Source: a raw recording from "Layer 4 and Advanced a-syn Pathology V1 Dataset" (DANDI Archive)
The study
Alpha-synuclein preformed fibrils, which seed Lewy-like aggregates, were injected into mouse primary visual cortex (V1), and neuronal calcium was imaged there in vivo in layer 4 (3-6 months after injection) and, in another mouse line, at an advanced stage of pathology.

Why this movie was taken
It is one of many runs collected to follow V1 activity; nobody chose it for what it shows. It is a visual stimulation run (labelled DG, read as drifting gratings) in a live Scnn1a-Cre:GCaMP8s mouse, 4 months after injection. Whether this mouse got fibrils or was a control is not stated, and stimulus times are not stored. GCaMP8s, mainly in layer 4 excitatory neurons, brightens when they fire; it does not label aggregates. Left: two-photon fluorescence, fixed contrast. Right: dF/F in the same field against each pixel's 30th percentile, black 0% to white +75%; fine speckle is noise, embossed edges are tissue motion. Imaged at 10 Hz, 4 raw frames averaged per movie frame (0.4 s); 150 frames, 0-59.6 s, an excerpt of a 1500-frame run. Frames were rigidly aligned and smoothed, so brief events are blurred. No scale; orientation may be rotated or mirrored.

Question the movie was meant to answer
Which cells in this V1 field change in calcium signal during the run, when, and are the changes shared or separate?

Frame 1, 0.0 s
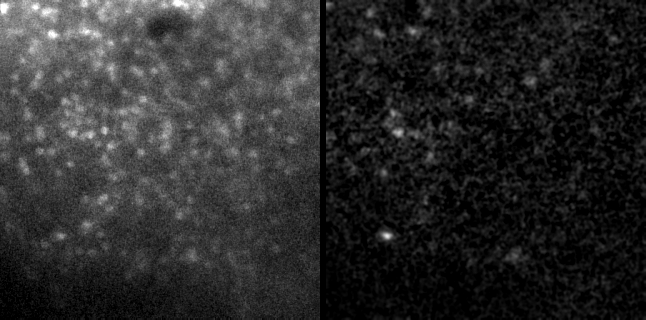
Layer 4 excitatory neurons of mouse primary visual cortex fill this field, packed as small GCaMP8s-expressing somata in a haze of labelled neurites and out-of-focus cells. A dark oval among them is probably a blood vessel, which carries no indicator and absorbs light. These neurons receive visual input from the thalamus and from one another, while local inhibition keeps firing sparse. Spikes open voltage-gated calcium channels, and calcium binding brightens GCaMP8s. In other V1 work, a drifting grating drives mainly cells tuned to its orientation or direction, and neighbouring mouse cells often differ in preference. The run can therefore show whether cells fire together or separately, though not which grating drove them, and whether this mouse carries fibril-seeded pathology is unknown.

At the start the population is mostly near baseline, with a few cells active on their own. One neuron in the sparsely labelled region stands far above its resting level in dF/F, and a weaker group, led by one soma, is raised within a dense cell cluster. Many somata that are bright in raw fluorescence show little dF/F, so their brightness probably reflects indicator level or resting calcium rather than current firing. One frame cannot tell whether the active cells are rising or decaying, or whether a stimulus is on.

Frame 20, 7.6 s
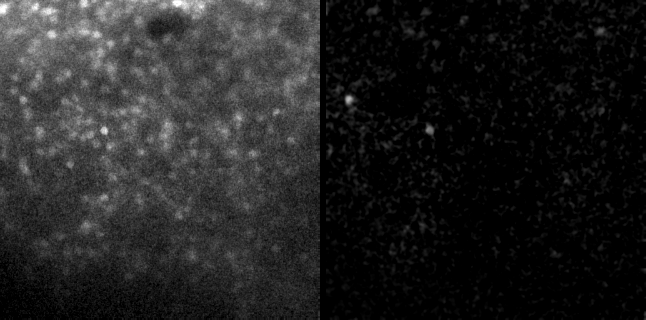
The layer 4 neurons pass activity between separate cells rather than rising together. The strongly active neuron in the sparsely labelled region was still climbing at 0 s. It stays high to about 2.8 s, has halved by 3.6-4 s and is essentially at baseline by 6 s. Isolated GCaMP8s transients usually decay within a second or so, so this plateau probably reflects repeated spiking, with calcium then cleared by pumps and exchangers once firing stopped.

As it winds down, other cells fire briefly: a soma between the dense labelling and the vessel peaks at 3.2 s and is nearly gone by 4 s, and one across the labelled zone is weakly raised from 3.6 to 4.4 s. The soma that led the dense cluster fades within about a second. A neighbouring soma, mildly raised at 2.4 and 4 s, falls back and is active again at 7.6 s, with a second cell at the edge of the field. Two distant cells active in one frame could share a drive, or simply coincide.

A faint field-wide lift near 6.4 s picks out few somata, so neuropil activity or tissue motion fits better than population firing. One soma beside the vessel rises with it but outlasts it to 6.8 s, so it probably fired.

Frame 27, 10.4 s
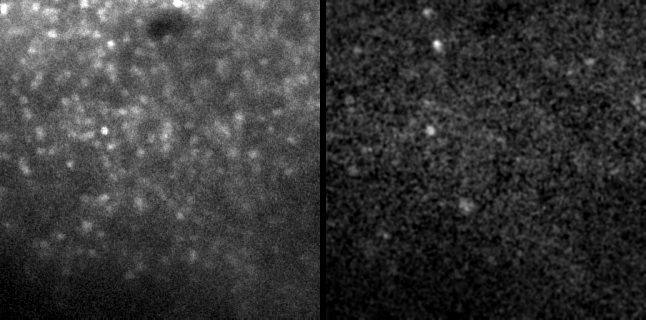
The layer 4 neurons hand activity on again, now with staggered starts and more cells overlapping. A soma on the vessel side, barely raised at 8.0 s, climbs by 8.4-8.8 s, is strongest at 9.6 s and stays high at 10.4 s. Two seconds of raised GCaMP8s signal probably reflects continued spiking. The dense-cluster soma dips near 8.4 s, then peaks at 10.0 s and is already weaker at 10.4 s, suggesting separate bursts. The edge cell fades by 9.6 s, while another near that edge peaks around 8.8 s and declines. A soma toward the sparsely labelled region brightens last.

A shared visual drive could recruit these cells at different delays, but their differing time courses fit separate tuning or spontaneous firing equally well. From 10.0 s a weak diffuse rise spreads between somata and seems to spare the vessel, so it probably includes neuropil calcium from many neurites, though a focus shift could contribute.

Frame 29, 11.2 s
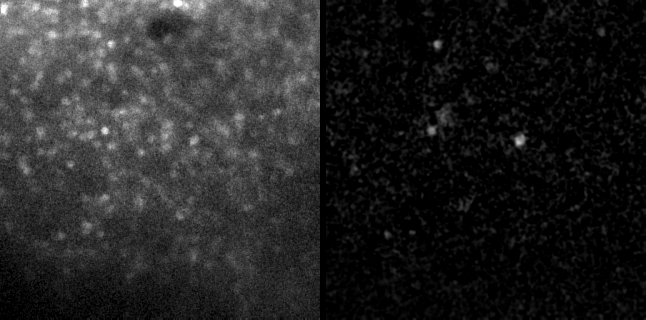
The layer 4 population hands activity to another cell while earlier responders wind down. A soma across the labelled zone from the dense cluster, near baseline at 10.4 s and at most faintly raised at 10.8 s, becomes the strongest in dF/F by 11.2 s and stands out in raw fluorescence too. That abrupt, single-cell rise fits a fresh spike burst; a focus shift should alter its neighbours as well.

The vessel-side and dense-cluster somata weaken but stay raised, whereas the soma toward the sparsely labelled region is almost at baseline. Their gradual decline probably reflects calcium clearance as firing slows. A faint patch beside the dense-cluster soma could be another weakly active cell or local neurites.

The diffuse rise collapses between 10.4 and 10.8 s while these somata remain active. It was therefore not simply their spillover; brief shared neuropil input or tissue movement could explain it. The new cell rises after it has gone, so somatic firing is still largely separate.

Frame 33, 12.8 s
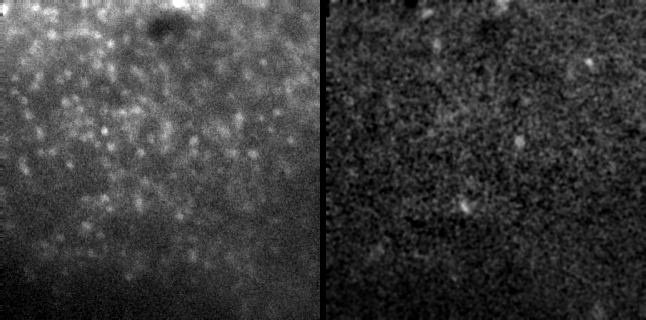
The layer 4 neurons keep handing activity between cells, then the whole field lifts at 12.8 s. The soma across from the dense cluster peaks at 11.6 s, stays high at 12.0 s and declines from 12.4 s, probably calcium clearing after a short burst. A cell between it and the vessel is active only briefly, peaking at 11.6 s and nearly gone by 12.4 s. The vessel-side soma dips at 11.6 s and recovers at 12.0 s, suggesting renewed spiking, while the dense-cluster soma fades. The soma toward the sparsely labelled region that brightened last before 10.4 s, and had fallen to baseline by 11.6 s, turns on again by 12.0 s and builds. Its restart precedes the lift, so it probably fired a second burst.

The lift spreads between somata and is weaker over the vessel, as neuropil calcium would be. However, the aligned image also shifts at its borders, showing that the tissue moved. Animal movement could change focus. In awake mice, running also raises layer 4 excitatory activity during visual stimulation, though hardly in darkness [PMC5030095]. A soma on the far side of the vessel, at most faint at 12.4 s, stands out at 12.8 s, but its rise is therefore less certain.

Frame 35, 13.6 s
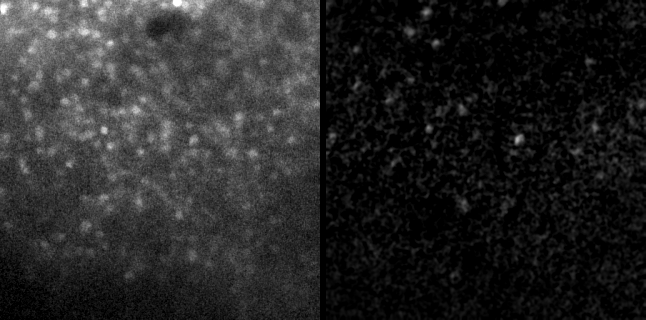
The layer 4 neurons return to sparse, separate activity as the field-wide lift subsides, weaker at 13.2 s and gone by 13.6 s. A mid-field soma stays clearly raised throughout, so its signal cannot be merely the lift and probably reflects continued or repeated spiking. The soma toward the sparsely labelled region, already active before the lift, fades steadily, as expected when calcium is cleared after firing slows.

A soma on the vessel's dense-labelling side sharpens at 13.2 s and then weakens. Another, between it and the mid-field cell, appears at 13.2 s and is already weaker at 13.6 s, fitting a short burst. The soma on the far side of the vessel falls quickly but remains faintly raised after the lift, which favours a real transient at 12.8 s.

Several weak somata now stand out, mostly in the densely labelled half. They may share a drive, but the lower background and a small tissue shift could also reveal them.

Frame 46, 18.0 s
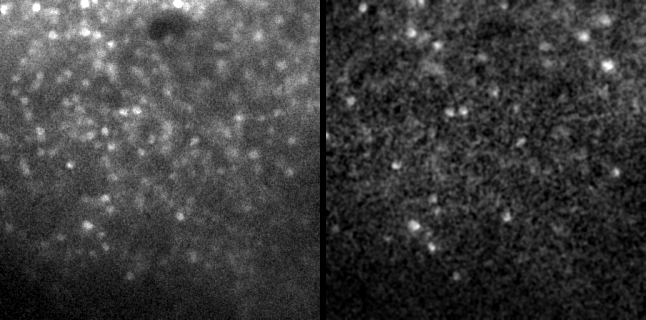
The layer 4 population recruits a scattered group of neurons almost together, then a second set joins as the first weakens. Only a few somata stand out at 14.4 s; one mid-field and two on the vessel's dense-labelling side are clearly up by 14.8 s. By 15.2 s, several are raised from the dense-labelling edge to the sparsely labelled region, and the soma across from the dense cluster rebounds after a dip, suggesting a new burst. Most remain raised at 16.4 s although the diffuse signal has nearly vanished, so neither neuropil spillover nor a general lift explains them. Onsets within about 0.8 s fit a shared drive, perhaps a grating or a change in arousal, more strongly than earlier coincidences did.

The soma across from the dense cluster peaks near 16.0 s and then fades, probably as firing slows and calcium is cleared. A soma beyond the vessel switches on by 17.2 s and strengthens by 17.6-18.0 s, when others join it, yet several of the first group are still raised. These later starts fit different tuning, but also separate spontaneous bursts. The diffuse lift at 18.0 s is weaker over the vessel, as neuropil calcium would be, and comes without a sideways tissue shift; it still makes the faintest new responses uncertain.

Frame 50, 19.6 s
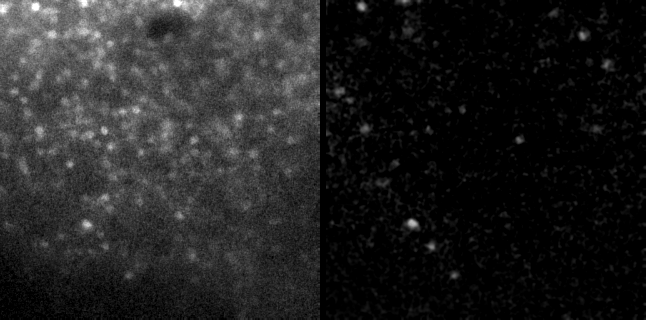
The layer 4 population winds down from its shared active period, and its neurons do so at different rates. As the diffuse lift drains over about 1.6 s, the brightest soma toward the sparsely labelled region still climbs to 18.4-18.8 s and remains clearly raised at 19.6 s, so it probably kept spiking while others slowed. A cell farther into that region, and one at the dense-labelling border, peak at 18.4 s, then fade.

Two adjacent mid-field somata are equally raised at 18.0 s, but part company at once: the one active since about 14.4 s weakens at 18.4 s while its neighbour, newly switched on, reaches its peak. Both are faint by 19.6 s. A shared input could end them both, but the opposite steps show that each follows its own firing. The somata beyond the vessel also fade, while the cell across from the dense cluster outlasts the pair. A soma in the dense labelling stays weakly visible at 19.2-19.6 s, but the falling background may simply reveal it.

Gradual loss of the lift fits calcium clearing from neuropil as input drops. The last drop is steeper, so a focus change could contribute and the field's quietness at 19.6 s may be overstated.

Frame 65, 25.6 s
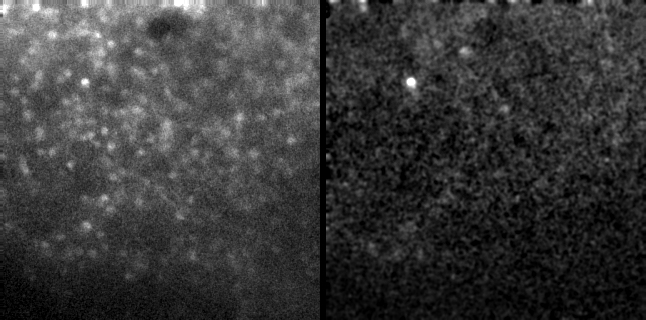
The layer 4 population falls nearly silent, then one neuron takes over with repeated activity. That soma, in the dense labelling, rises by 21.6 s, is near baseline at 23.6 s, returns strongly by 24.4-24.8 s and holds that level to 25.6 s. It probably fired two separate bursts, with calcium cleared between them. Its second rise comes while hardly any other soma is active, so it needs no shared population event.

The earlier responders drop out one by one, and the field is at its darkest around 20.0-20.4 s. The long-active soma toward the sparsely labelled region weakens sharply by 20.4-20.8 s and lingers faintly to 23.6 s, while a cell farther in is raised again at 22.4 s before disappearing. Two somata beyond the vessel also end at different times.

At 25.6 s a diffuse lift coincides with shifted image borders, as at 12.8 s. This time the vessel, which has no indicator, brightens by about 16%, as much as the tissue around it. Movement or out-of-focus light therefore fits better than local neuropil calcium alone, though arousal-related activity could contribute. Two somata that emerge with it, one beside the vessel and one mid-field, remain uncertain.

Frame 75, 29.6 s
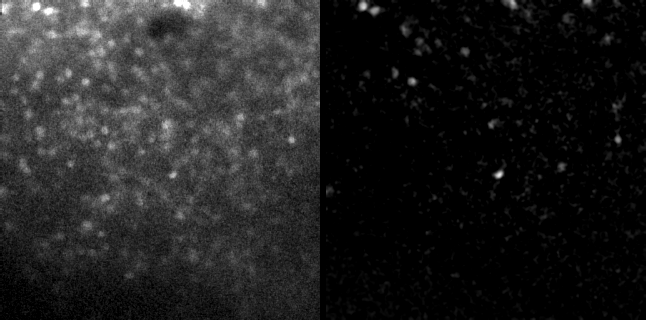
The layer 4 population moves from two separately active neurons to a scattered, near-synchronous recruitment. The dense-labelling soma keeps firing, probably, while a soma beyond the vessel switches on strongly by 26.4 s, when the diffuse lift has weakened. Two adjacent somata at the dense-labelling edge join by 26.8 s, though border shifts make their exact onset uncertain.

Between 27.6 and 28.4 s, cells beside the vessel, mid-field and across the dense labelling rise together; one toward the sparsely labelled region was already faint. Most stay raised at 28.8 s as the diffuse signal drops, so this is not simply a neuropil or focus change. As at 15.2 s, a shared visual or arousal drive is likely, with cells responding to different degrees.

By 29.6 s most are fading, probably as firing slows and calcium is cleared, while one mid-field soma remains strongest. The vessel-side cell left uncertain at 25.6 s stayed faintly visible after that lift, supporting genuine activity; the mid-field one did not.

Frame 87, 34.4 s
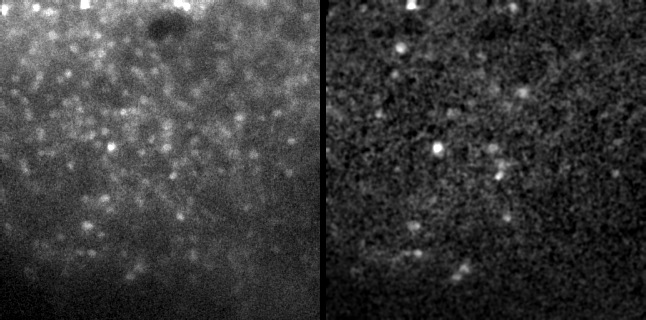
The layer 4 population falls quiet as the last recruitment ends, then re-engages through a few persistent cells and a wider second wave. The mid-field soma that outlasted the others weakens by 30.4 s and is faint at 31.2 s, but is strong again by 31.6 s and still raised at 32.0 s, probably from a renewed burst. A cell between it and the vessel is active only at about 31.2-31.6 s. A soma at the dense-labelling edge turns on between 31.6 and 32.0 s and stays raised. By 32.0 s there is almost no diffuse signal, so these look like separate cellular activity.

From 33.2 to 33.6 s more neurons join: a neighbour touching the mid-field soma first, then one in the dense labelling and an adjacent pair of spots (two cells, or a soma and its process) in the sparsely labelled region. The dense-labelling soma becomes strongest at 34.0 s, in raw fluorescence too, and by 34.4 s others appear on both sides of it. This staggered recruitment fits a shared visual or arousal drive. The accompanying lift is weaker over the vessel, but the borders also shift slightly, so the faintest late responders remain uncertain.

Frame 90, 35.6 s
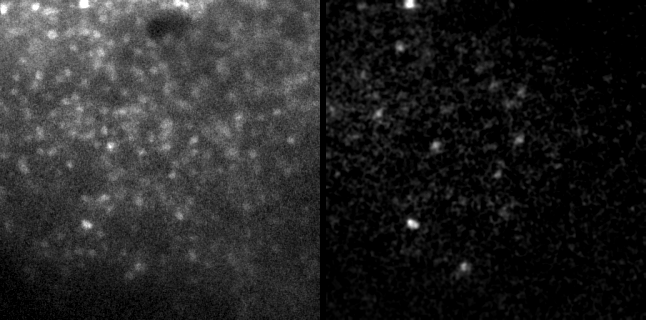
The layer 4 population winds down from its second wave, but two neurons start fresh activity as others fade. A soma toward the sparsely labelled region, only weakly raised at 34.4-34.8 s, jumps by 35.2 s and is the strongest away from the field edge at 35.6 s, in raw fluorescence too. Another, between the mid-field cells and the far side of the vessel, is clear at 35.2 s and already weaker at 35.6 s. Both rise while the diffuse signal is past its peak and hardly changing, so they probably reflect new spike bursts rather than a general lift.

The dense-labelling soma declines steadily, while the mid-field soma stays high to 34.8 s before fading, probably through calcium clearance as firing slows. In the sparsely labelled pair, one spot persists while the other fades, favouring two cells over a soma and its process.

The diffuse signal then collapses by 35.6 s, most of all beyond the vessel. Neuropil input may be ending, but an uneven focus change could exaggerate the quiet there.

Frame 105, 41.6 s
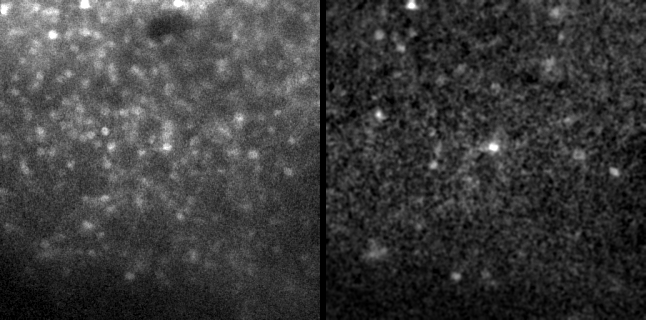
The layer 4 population completes another cycle: a small group fires, activity thins to a few cells, and a different mix restarts. By 37.2-37.6 s two dense-labelling somata, still moderately raised from the last wave, strengthen, and a cell far beyond the vessel switches on. They stay raised at 38.4 s as the diffuse lift recedes, so they are probably genuine bursts rather than spillover.

By 39.6 s most signals are lost, including the long-active soma toward the sparsely labelled region. A handful of somata in the dense labelling and at its edge remain raised, and outside them one distant cell is briefly active, strongest at 39.6 s and faint by 40.0-40.4 s. Such scattered survivors fit separate firing rather than a shared event.

At 41.6 s a mid-field soma, near baseline to 41.2 s, becomes the strongest within the field, in raw fluorescence too. The far cell and a dense-labelling soma had begun to return by 41.2 s. Starts this close fit shared visual or arousal drive, though the renewed diffuse lift makes fainter cells uncertain. In the sparsely labelled pair, the other spot is now raised while its partner is not, strengthening the case for two separate neurons.

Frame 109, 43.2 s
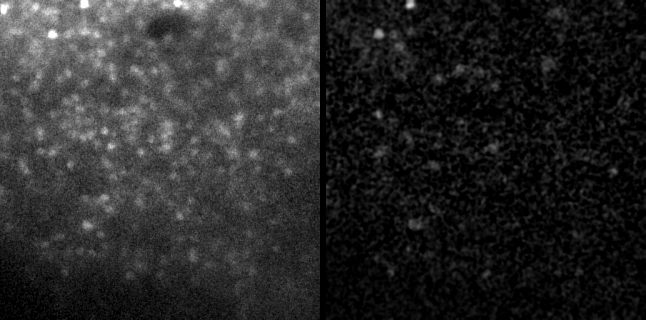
The layer 4 population closes this cycle, its members peaking at slightly different times before falling quiet almost together. The mid-field soma is at full strength at 41.6-42.0 s, while the far cell beyond the vessel is still climbing and peaks at 42.0 s. Both weaken by 42.4 s, drop steeply and are faint by 43.2 s. Loss over roughly a second fits GCaMP8s decay as calcium is cleared after spiking stops. Both also stay strong at 42.0 s, when the diffuse lift has dropped sharply, confirming that they were firing rather than riding on it.

A broader patch on the far side of the vessel also peaks around 42.0-42.4 s and is weak by 43.2 s; it is probably an out-of-focus soma or local neurites. Against this decline, a dense-labelling soma strengthens gently through 43.2 s, so it probably has its own drive. The shared decline suggests that a common input ended, though a slight focus change could exaggerate the quiet.

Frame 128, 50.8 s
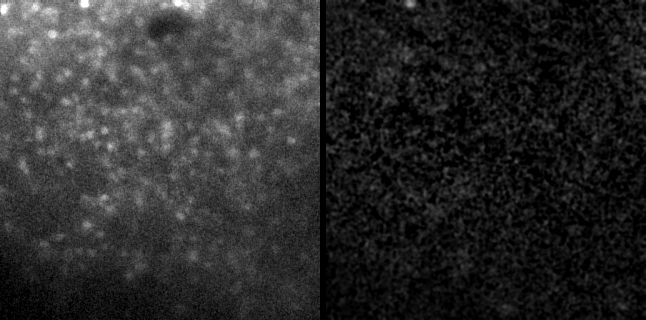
The layer 4 population settles into its longest sparse stretch so far, with isolated neurons firing in turn instead of a new shared wave. The dense-labelling soma that outlasted the last cycle weakens at 44.4 s but stays mildly raised to about 47 s, so its activity was prolonged rather than a short burst. A soma across the labelled zone is strongly active from 45.2 to 46.0 s, in raw fluorescence too, and weak by 47.2 s, when a different cell between the dense labelling and the vessel peaks; that one is only faint by 48.4 s. These successive rises fit separate bursts, each followed by calcium clearance. A cell at the field edge rebounds by 45.2 s, stays high through 48.4 s and then weakens, probably firing repeatedly.

The quiet is broken by two field-wide lifts that recruit hardly any somata. At 46.0-46.4 s the lift is about as strong as those of the earlier episodes, yet only one further mid-field soma rises with it. A second grows from 49.6 s, strongest beyond the vessel, peaks at 50.4 s and has halved by 50.8 s. The vessel brightens nearly as much as the tissue in both and the borders shift slightly, so movement, out-of-focus light or weak neuropil input fits better than local firing. The scarcity of somata supports loss of a shared drive after 43 s, though whether a grating ended is unknown.

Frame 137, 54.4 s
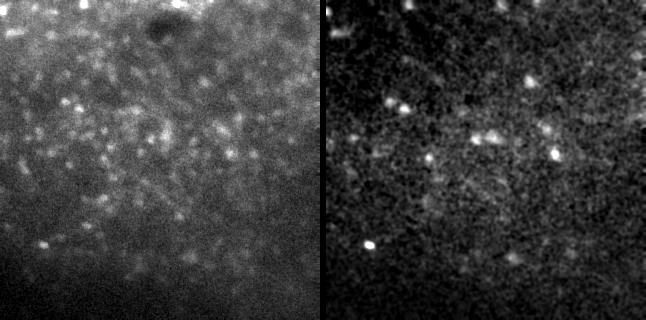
The layer 4 population leaves its long quiet through a scattered, near-common recruitment that grows in two steps. Apart from the field-edge cell almost nothing is active at 51.2 s, yet by 52.0 s somata beyond the vessel, mid-field and in the sparsely labelled region are raised. Their first faint rise at 51.6 s coincides with a brief diffuse lift, but that lift has faded by 52.0-52.4 s while the somata have strengthened and hold against a dark background. Such separated cells starting together favour a shared visual or arousal drive over neuropil spillover or a focus change.

Neighbours still differ: in the dense labelling, a faint pair at 52.0 s is replaced by a separate adjacent pair by 52.8 s, which strengthens to 54.4 s. At 53.6 s a soma touching the weaker mid-field one jumps abruptly, and another begins toward the dense labelling.

By 54.4 s most of these cells are raised at once, and the sparsely labelled soma, after fluctuating, is among the strongest, in raw fluorescence too. Repeated spiking probably sustains them. The larger diffuse lift builds after the somatic onsets, so it may reflect growing neuropil input, but it makes the faintest late responders uncertain.

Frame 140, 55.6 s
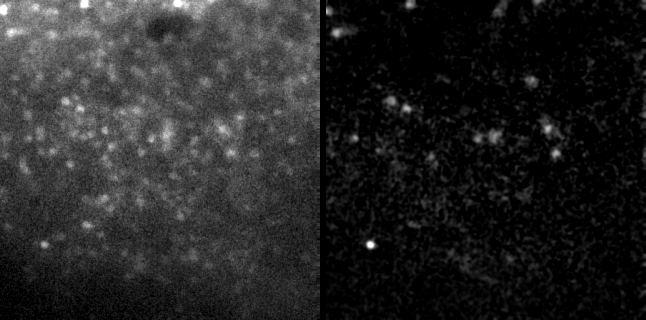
The layer 4 population winds down from this recruitment, with most of its members fading together but not at one rate. Two go first: a soma toward the dense labelling and a cell in the sparsely labelled region are already weaker at 54.8 s, so their bursts were probably brief. One mid-field soma instead holds its peak to 54.8 s before falling, while the soma touching it declines more gently.

Of two close neighbours beyond that pair, one drops steadily from its strong peak while the other holds to 55.2 s and is about level with it, or slightly brighter, by 55.6 s. Such convergence from unequal starts suggests that they keep separate firing patterns within the shared episode. The strongest sparsely labelled soma stays high throughout, probably still spiking.

The diffuse signal drains in steps, most sharply after 55.2 s, yet the remaining somata persist, so they were not spillover. Waning shared input fits, though a focus change could deepen the final darkening.

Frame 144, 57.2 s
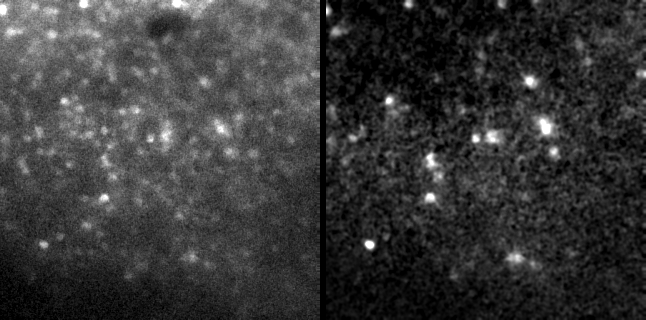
The layer 4 population re-engages before it has fallen fully silent, so the wind-down at 55.6 s was a pause in this episode rather than its end. Activity is weakest around 55.6-56.0 s, and the return is staggered. By 56.0-56.4 s a soma toward the dense labelling has recovered and a new neighbour has joined it, while several mid-field and far cells are still low. A soma toward the sparsely labelled region, near baseline at 56.4 s, then jumps to strong by 56.8 s, in raw fluorescence too, which fits a sudden spike burst.

Earlier members return at different rates. The larger mid-field soma is strongest at 56.8 s, its smaller neighbour at 57.2 s. One of the two close neighbours beyond them surges from 56.8 s while the other recovers only modestly, and a cell nearer the vessel brightens sharply. In the dense-labelling pair one soma stays active while its partner is lost. This mix fits renewed shared visual or arousal drive filtered by each cell's own inputs.

The strongest sparsely labelled soma stays high throughout, probably still spiking. A diffuse lift arrives with the wider recruitment, perhaps from neuropil input, but is too weak to explain these somata.

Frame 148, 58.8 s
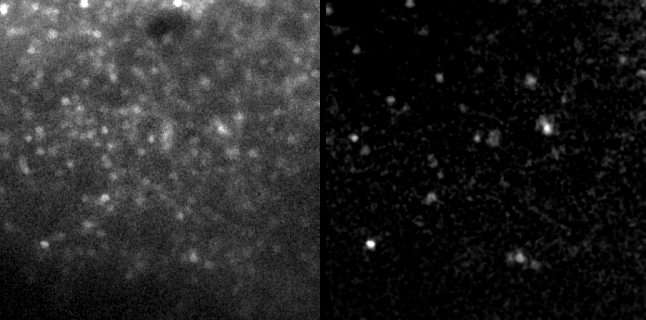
The layer 4 population winds down again, but two neurons are still building as the others fade. A cell far into the sparsely labelled region strengthens to 57.6 s, stays high at 58.0 s and falls by 58.8 s, and one at the dense-labelling edge peaks only at 57.6-58.0 s. Their late peaks probably reflect separate spike bursts within the shared episode. In the dense-labelling pair, the lost partner returns at 57.6-58.0 s as the active one weakens, so each keeps its own timing.

The adjacent mid-field somata and the cell nearer the vessel fade over about 1.5 s, as expected if firing slows and calcium is cleared. One of the two close neighbours and the strongest sparsely labelled soma outlast them, probably with continued spiking.

The diffuse signal then collapses between 58.4 and 58.8 s, faster than these somata decay. Neuropil input may have ended, but so abrupt a drop could include tissue movement in depth, as the image does not shift sideways then; that would also exaggerate the final dimming.

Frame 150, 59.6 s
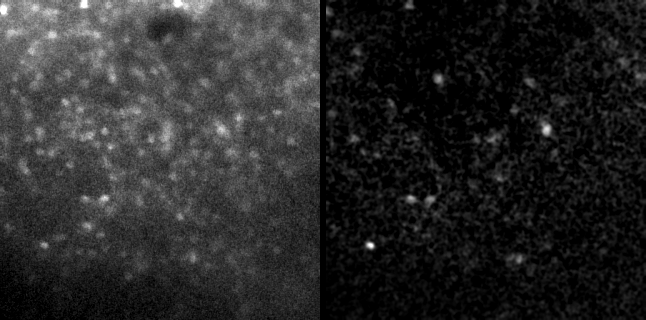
The layer 4 population reaches the low point of this wind-down at 59.2 s, with almost no diffuse signal and a scatter of weakening somata, then one new cell fires as the excerpt ends. A soma beside a weakly raised neighbour, toward the sparsely labelled region, is undetectable until 59.2 s and clear at 59.6 s, in raw fluorescence too. Its neighbour changes far less, so a fresh spike burst fits better than a focus shift. A dense-labelling soma also dips and then strengthens, probably firing again.

The remaining dense-labelling somata and the group far into the sparsely labelled region keep fading, as expected with calcium clearance. The surviving close neighbour weakens but persists, and the strongest sparsely labelled soma stays high, probably still spiking. A faint diffuse signal returns at 59.6 s, too weak to explain the new soma.

Over this minute, neurons share several loosely timed episodes, yet start, peak and stop individually. That fits common visual or arousal drive plus cell-specific input, but without stimulus times neither can be assigned.

